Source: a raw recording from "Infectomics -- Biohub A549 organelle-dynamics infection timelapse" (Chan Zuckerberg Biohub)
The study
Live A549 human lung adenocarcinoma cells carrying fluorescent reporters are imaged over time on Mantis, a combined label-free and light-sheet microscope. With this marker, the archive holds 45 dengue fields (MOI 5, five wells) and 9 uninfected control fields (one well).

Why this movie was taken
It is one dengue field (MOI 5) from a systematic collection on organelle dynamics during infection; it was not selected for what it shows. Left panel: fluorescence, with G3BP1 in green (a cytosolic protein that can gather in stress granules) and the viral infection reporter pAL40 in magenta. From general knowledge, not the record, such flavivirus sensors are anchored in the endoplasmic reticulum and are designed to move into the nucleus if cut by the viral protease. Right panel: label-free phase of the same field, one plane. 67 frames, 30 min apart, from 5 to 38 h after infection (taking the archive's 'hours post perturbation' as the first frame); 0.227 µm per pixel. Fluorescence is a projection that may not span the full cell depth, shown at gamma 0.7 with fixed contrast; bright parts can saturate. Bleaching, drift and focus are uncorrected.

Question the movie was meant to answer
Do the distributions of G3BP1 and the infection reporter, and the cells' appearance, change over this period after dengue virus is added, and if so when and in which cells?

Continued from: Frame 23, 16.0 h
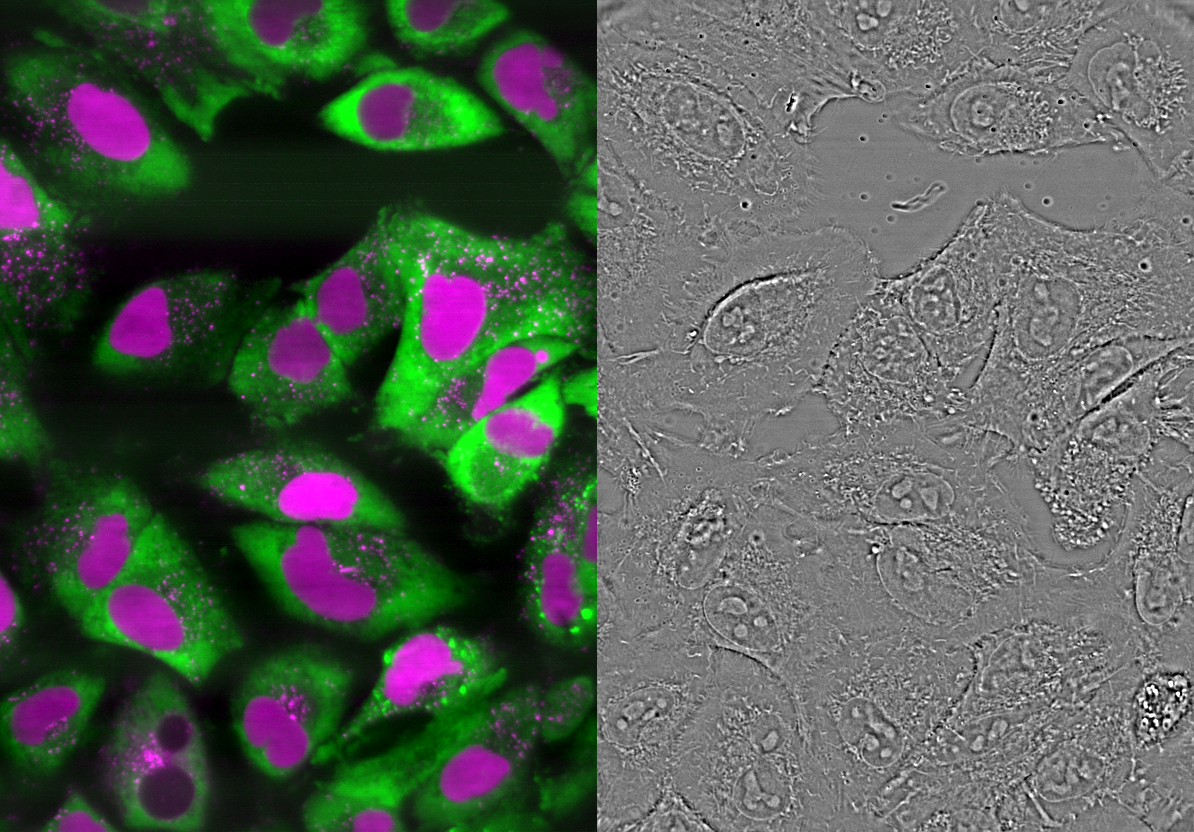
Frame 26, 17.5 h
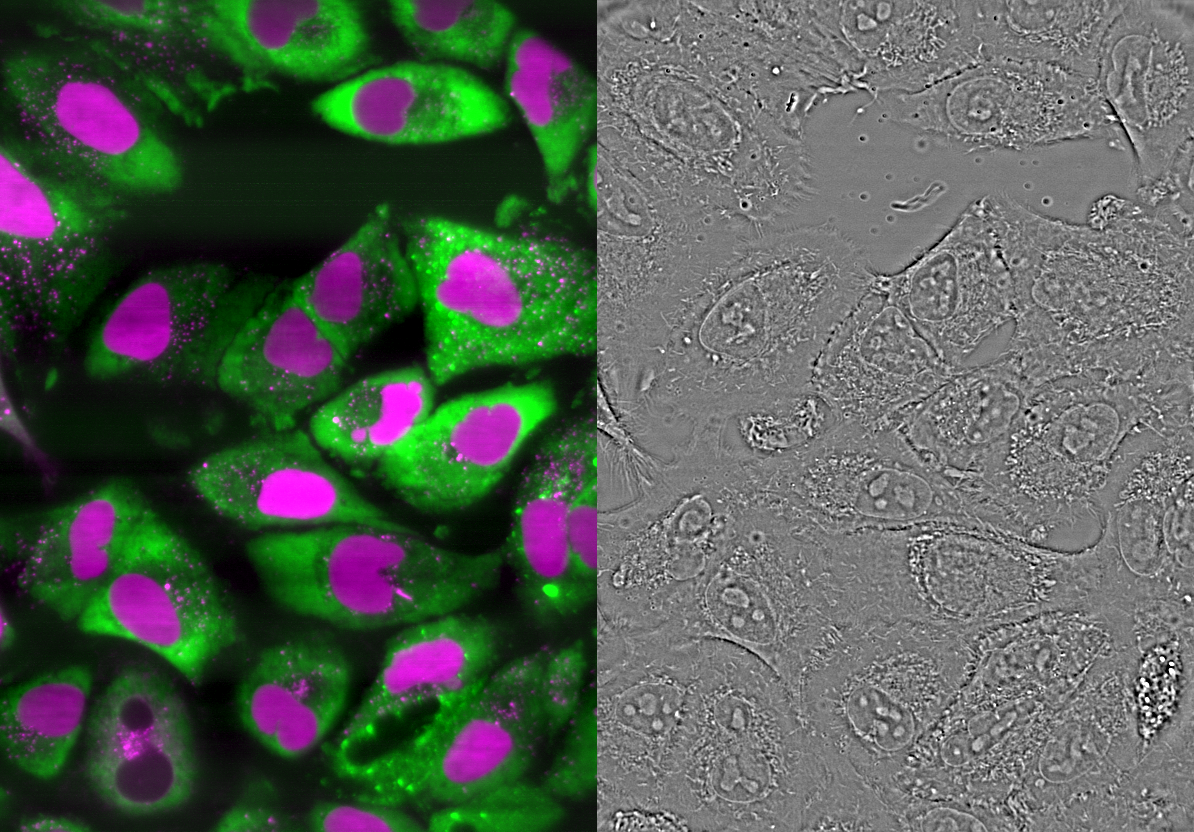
G3BP1 condensation is dynamic and is appearing in more cells. In the lower central daughter, the ring of foci lasts to 16.5 h and largely dissolves by 17.0 h, fitting reversible stress granules. The right-edge cell instead goes from several foci to one dominant focus, perhaps by fusion, although a bleb remains possible. By 17.5 h the large right-hand cell, which is the former migrating cell, gains fine G3BP1 foci with no matching reporter; they had been absent at 17.0 h.

New foci at 17.0 to 17.5 h surround a dark oval, a nucleus, in the cell below the lower daughter. This cell has shown no detectable reporter since the start, in puncta or nucleus, so it probably carries little or no sensor. Its foci show that it is stressed but cannot say whether viral protease is active in it.

The squeezed cell keeps its nuclear buds after freeing itself, and its reporter intensifies. Below the upper daughter, a nucleus bends further around a G3BP1-poor zone containing a reporter rod, perhaps pushed by reorganised ER or Golgi; in other studies flaviviruses gather their replication membranes beside the nucleus (PMC10754076).

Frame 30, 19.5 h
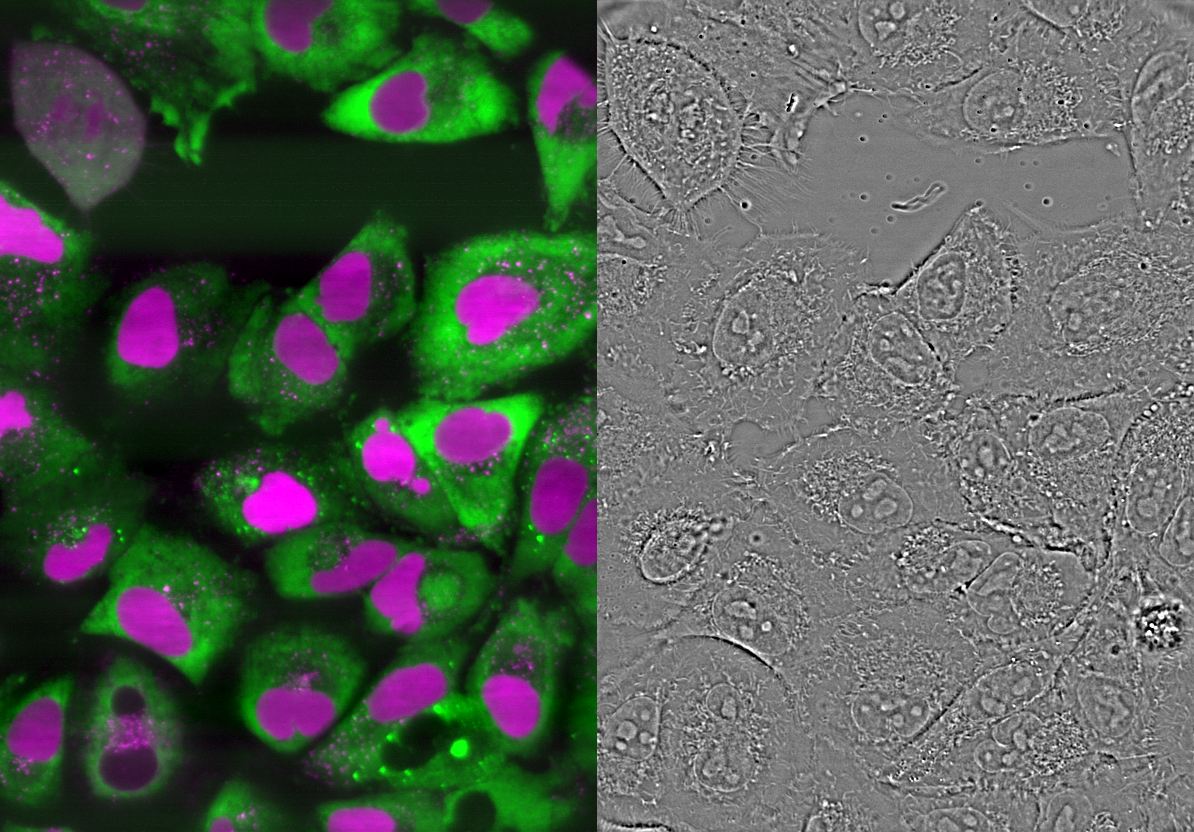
G3BP1 condensation is reversing in some cells and starting in others, supporting dynamic stress granules rather than fixed aggregates. In the large right-hand cell, the granules coarsen at 18.0 h and are gone by 18.5 h. The upper central daughter, whose intensely filled nucleus had kept diffuse G3BP1 until now, gains its first foci by 19.0 h, beside a broader juxtanuclear G3BP1 patch, while its sister, which formed foci earlier, stays mostly diffuse. New foci also appear by 18.5 h in the cell with nuclear buds and in a contracting cell at left, where blebs could contribute. The cell without detectable sensor instead consolidates its foci into larger, persistent bodies.

Reporter-positive cells still divide: the indented-nucleus cell forms a metaphase plate by 18.0 h and two daughters by 18.5 h, so its earlier indentation may have been premitotic rather than viral. Yet one daughter's nucleus soon bends around a rounded cytoplasmic zone. By 19.5 h the strongly reporter-filled upper-left cell is apparently in anaphase, its nuclear reporter dispersed.

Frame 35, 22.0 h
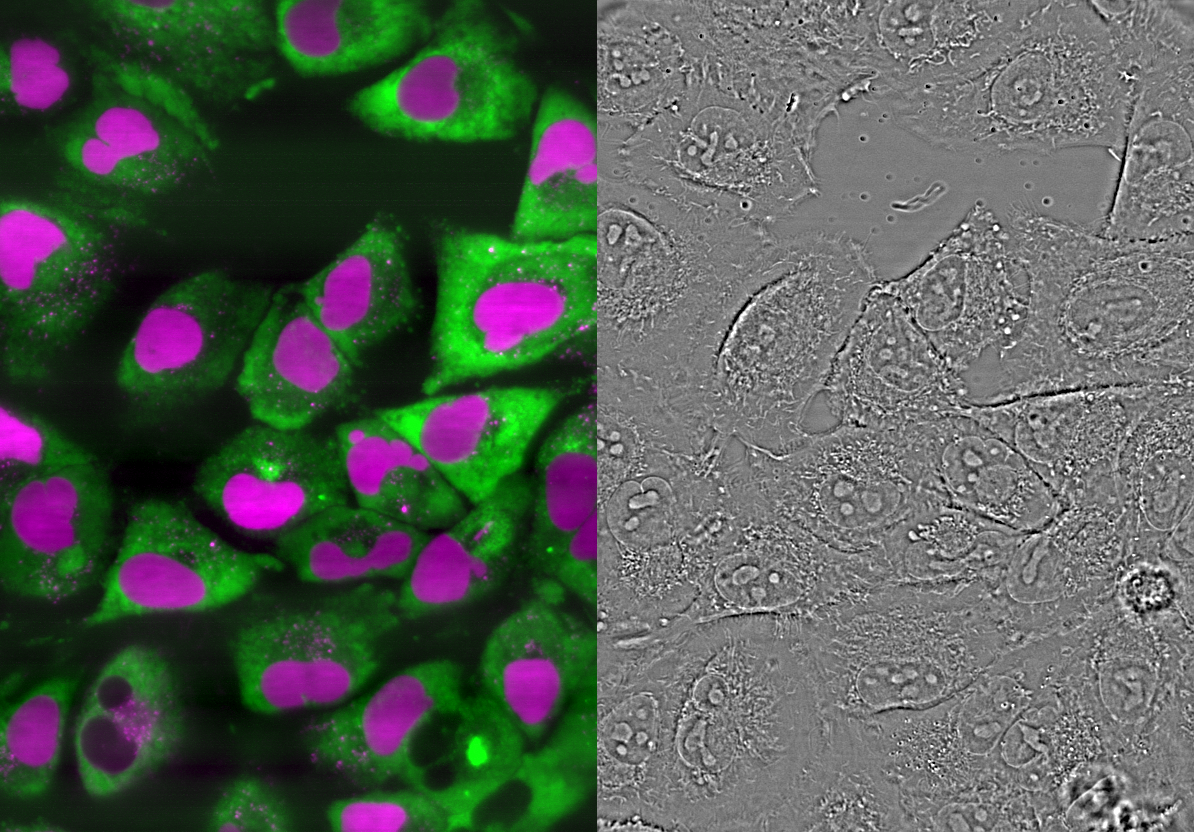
Nuclei are increasingly bending around reorganised cytoplasm, including in cells that have not just divided. In the upper central daughter, the nucleus becomes kidney-shaped around the juxtanuclear G3BP1 patch, which sharpens from 21.0 h as peripheral foci dwindle. This strengthens the idea that expanding perinuclear membranes, perhaps viral replication ER or displaced Golgi, press on the nucleus. The patch may be G3BP1 gathered there (in other work dengue's non-coding RNA targets it, PMC4081823) or simply thicker cytoplasm. The budded nucleus also becomes deeply lobed, and a daughter of the 18.5 h division develops a dumbbell-shaped nucleus.

The upper-left cell furrows at 20.0 h and has two daughters by 20.5 h, both nuclei already intensely reporter-filled. Such rapid recapture suggests that the mother's soluble, already released reporter was re-imported, without requiring new cleavage.

The cell without detectable sensor consolidates its foci into one persistent body. The contracted left cell re-spreads, and the bottom cell still excludes reporter from both nuclear compartments.

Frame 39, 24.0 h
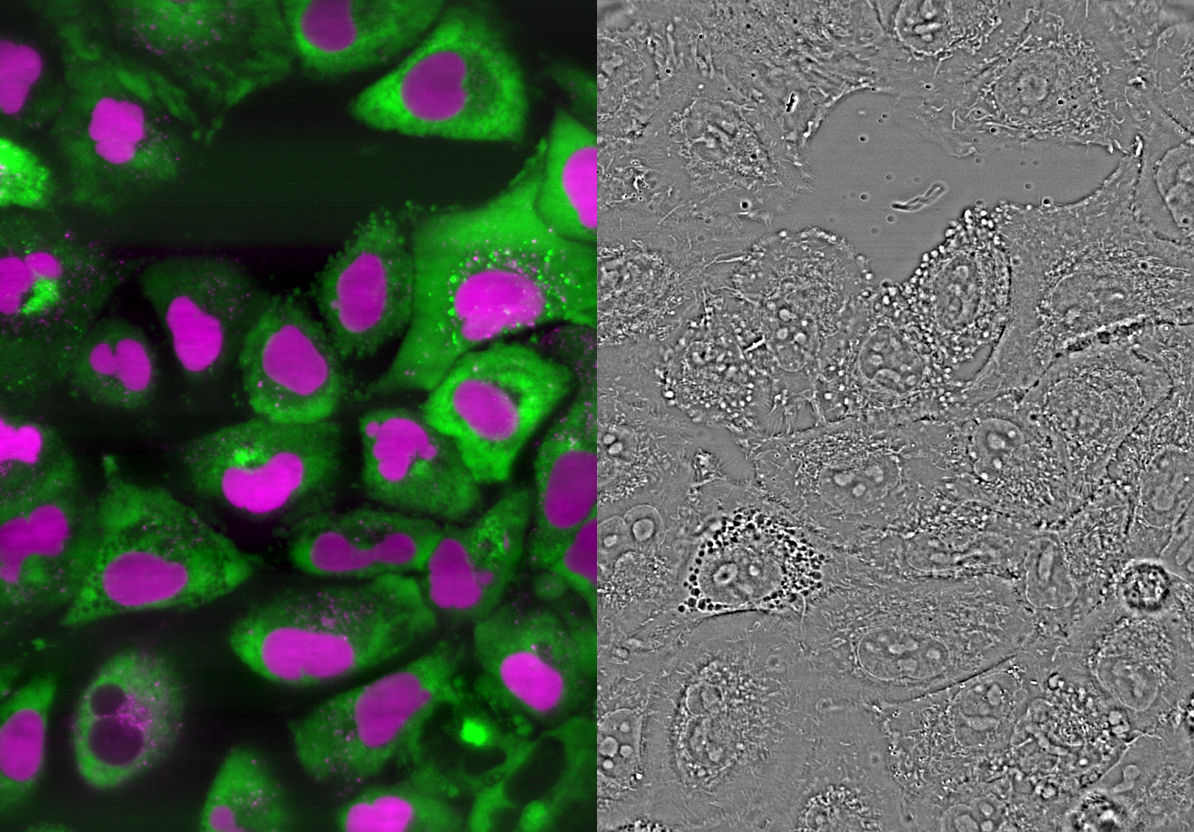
Dengue-exposed cells now show separate responses: division, juxtanuclear G3BP1 gathering and vacuolation. The reporter-filled cell left of the central pair rounds by 22.5 h, spilling its nuclear reporter through the cell. By 23.0 h it has made two blebbing daughters, and by 23.5 h both have refilled nuclei, again consistent with re-import of already released reporter. One nucleus is bilobed by 24.0 h.

At the left edge, a second cell condenses G3BP1 in a nuclear indentation by 23.5 h. The indentation came first, so G3BP1 probably gathers at a pre-existing perinuclear compartment, perhaps replication membranes. In the large right-hand cell, G3BP1 foci return by 23.0 h and multiply around the nucleus, fitting renewed stress-granule assembly.

The triangular cell at lower left fills with G3BP1-free, phase-dark vesicles from 23.5 h. They could be swollen endosomes, macropinosomes or dilated ER; Zika virus, a relative, induces ER-derived vacuoles (PMC6971992). The central pair instead grows G3BP1-containing surface blebs, confirming that peripheral spots can mimic granules. The bottom cell's nuclei remain reporter-poor.

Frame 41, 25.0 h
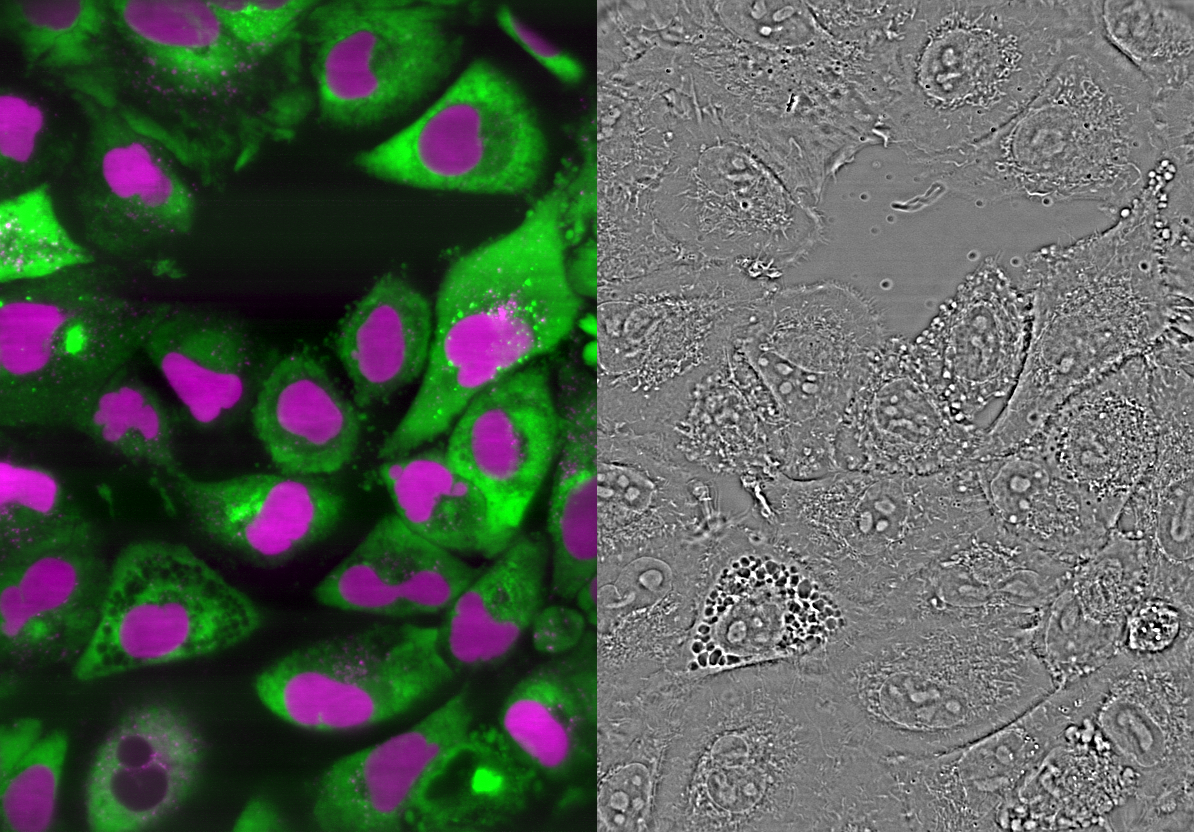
Perinuclear G3BP1 is condensing further at the left edge, while vacuoles coarsen in the triangular cell. The left-edge cell's elongated G3BP1 patch, lodged between nuclear lobes at 24.0 h, compacts by 24.5 h and is a dense body beside a rounder nucleus at 25.0 h. Such compaction makes simple cytoplasmic thickness unlikely here; granule coalescence or gathering into an aggregate could produce it. The body resembles the one persisting in the cell without detectable sensor, but that cell cannot report protease, so the resemblance does not show that the form is independent of infection.

Nuclear bending is reversible: the upper central daughter largely loses its indentation while its looser G3BP1 patch remains, weakening the idea that this compartment steadily presses on the nucleus. The large right-hand cell keeps foci, now clustered over one side of its nucleus; many overlap reporter puncta, so not all need be stress granules.

The triangular cell's vacuoles become larger and tightly packed, probably by fusion or swelling, yet it remains attached with a reporter-filled nucleus. The bottom cell's nuclei still exclude reporter.

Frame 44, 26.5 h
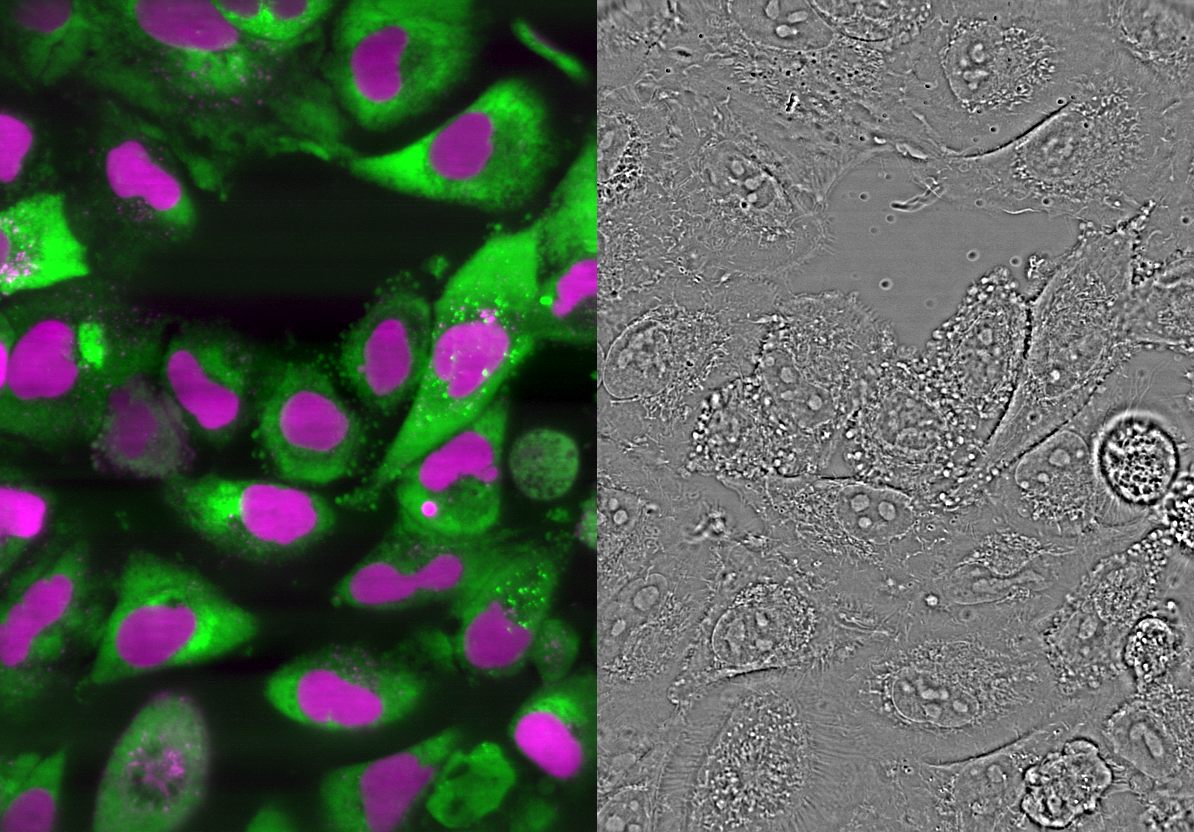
Several cells lose nuclear compartmentation, while others reverse earlier changes. The triangular cell clears its packed vacuoles between 26.0 and 26.5 h and stays attached with a reporter-filled nucleus, so its vacuolation was not terminal; emptying or shrinkage of swollen endosomes could explain it. Its counterpart below the large right-hand cell vacuolates by 25.5 h, rounds by 26.0 h and disperses its nuclear reporter, leaving mitosis and death both open.

The bottom cell loses both G3BP1-excluding compartments at 26.5 h while reporter gathers centrally, fitting mitotic envelope breakdown. The blebbing cell left of the central pair, apparently a 23.0 h daughter, also spills nuclear reporter; so soon after division, envelope damage is likelier.

G3BP1 bodies prove dynamic: the left-edge body loosens again, and the long-persistent one in the reporter-negative cell disappears as that cell contracts into lobes, perhaps dying. New juxtanuclear foci form in a cell at lower right, and the budded nucleus gains a separate reporter-filled body, perhaps a detached micronucleus.

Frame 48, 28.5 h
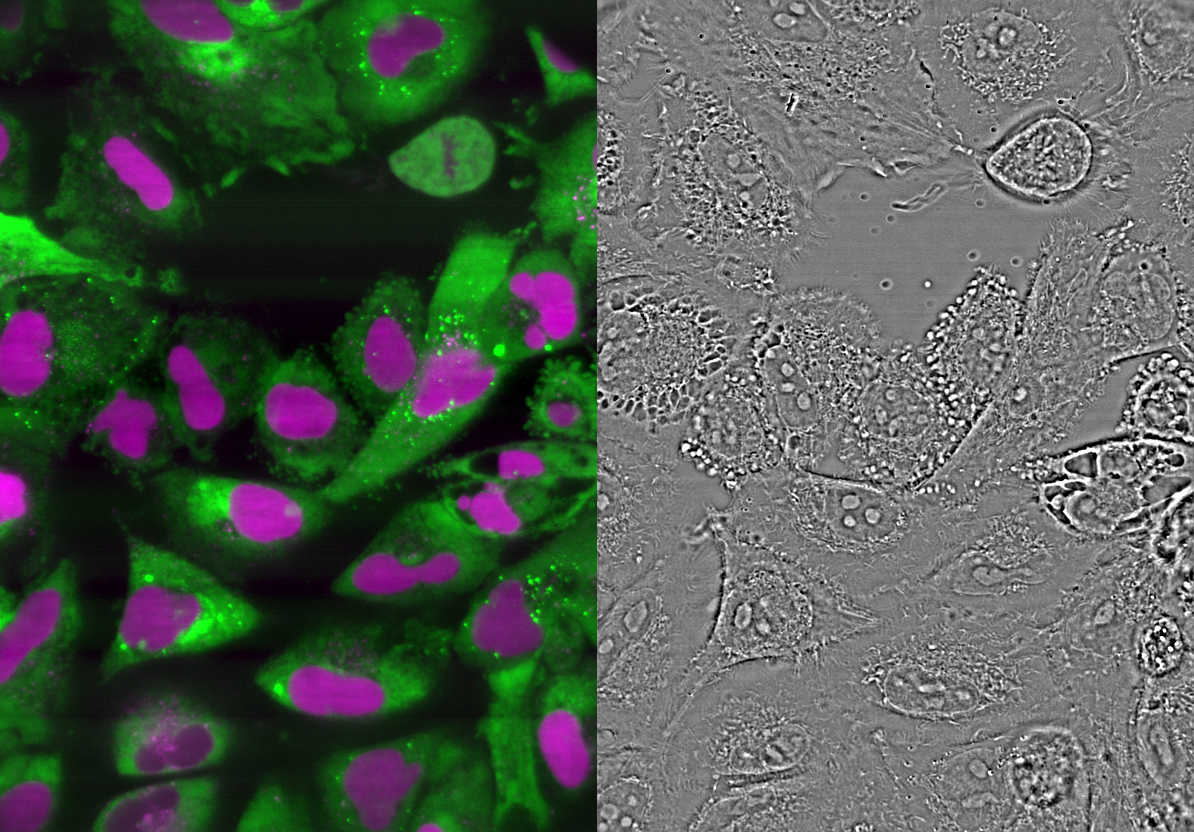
Mitosis explains two of the compartment losses at 26.5 h. The rounded cell below the large right-hand cell and the bottom cell each give two blebbing daughters by 27.0 h, and both pairs rebuild nuclei. The bottom pair's nuclei stay dim, consistent with little released reporter. The blebbing cell left of the central pair instead refills one irregular nucleus by 27.0 h without visible division. That fits transient envelope rupture and repair better than lasting damage. Reporter-positive cells still enter division: the upper-right cell forms a metaphase plate between 28.0 and 28.5 h.

G3BP1 remains dynamic. The left-edge cell's dense body loosens from 27.5 h and is replaced by scattered foci at 28.5 h as peripheral vacuoles appear, suggesting a reversible assembly. New foci ring the upper cell's nucleus at 28.5 h, likely stress granules, and the triangular cell gains several from 27.5 h.

Vacuoles also swell in the budded-nucleus cell and an adjacent one, probably a new daughter. The contracted reporter-negative cell loses G3BP1 signal and stays shrunken, supporting death.

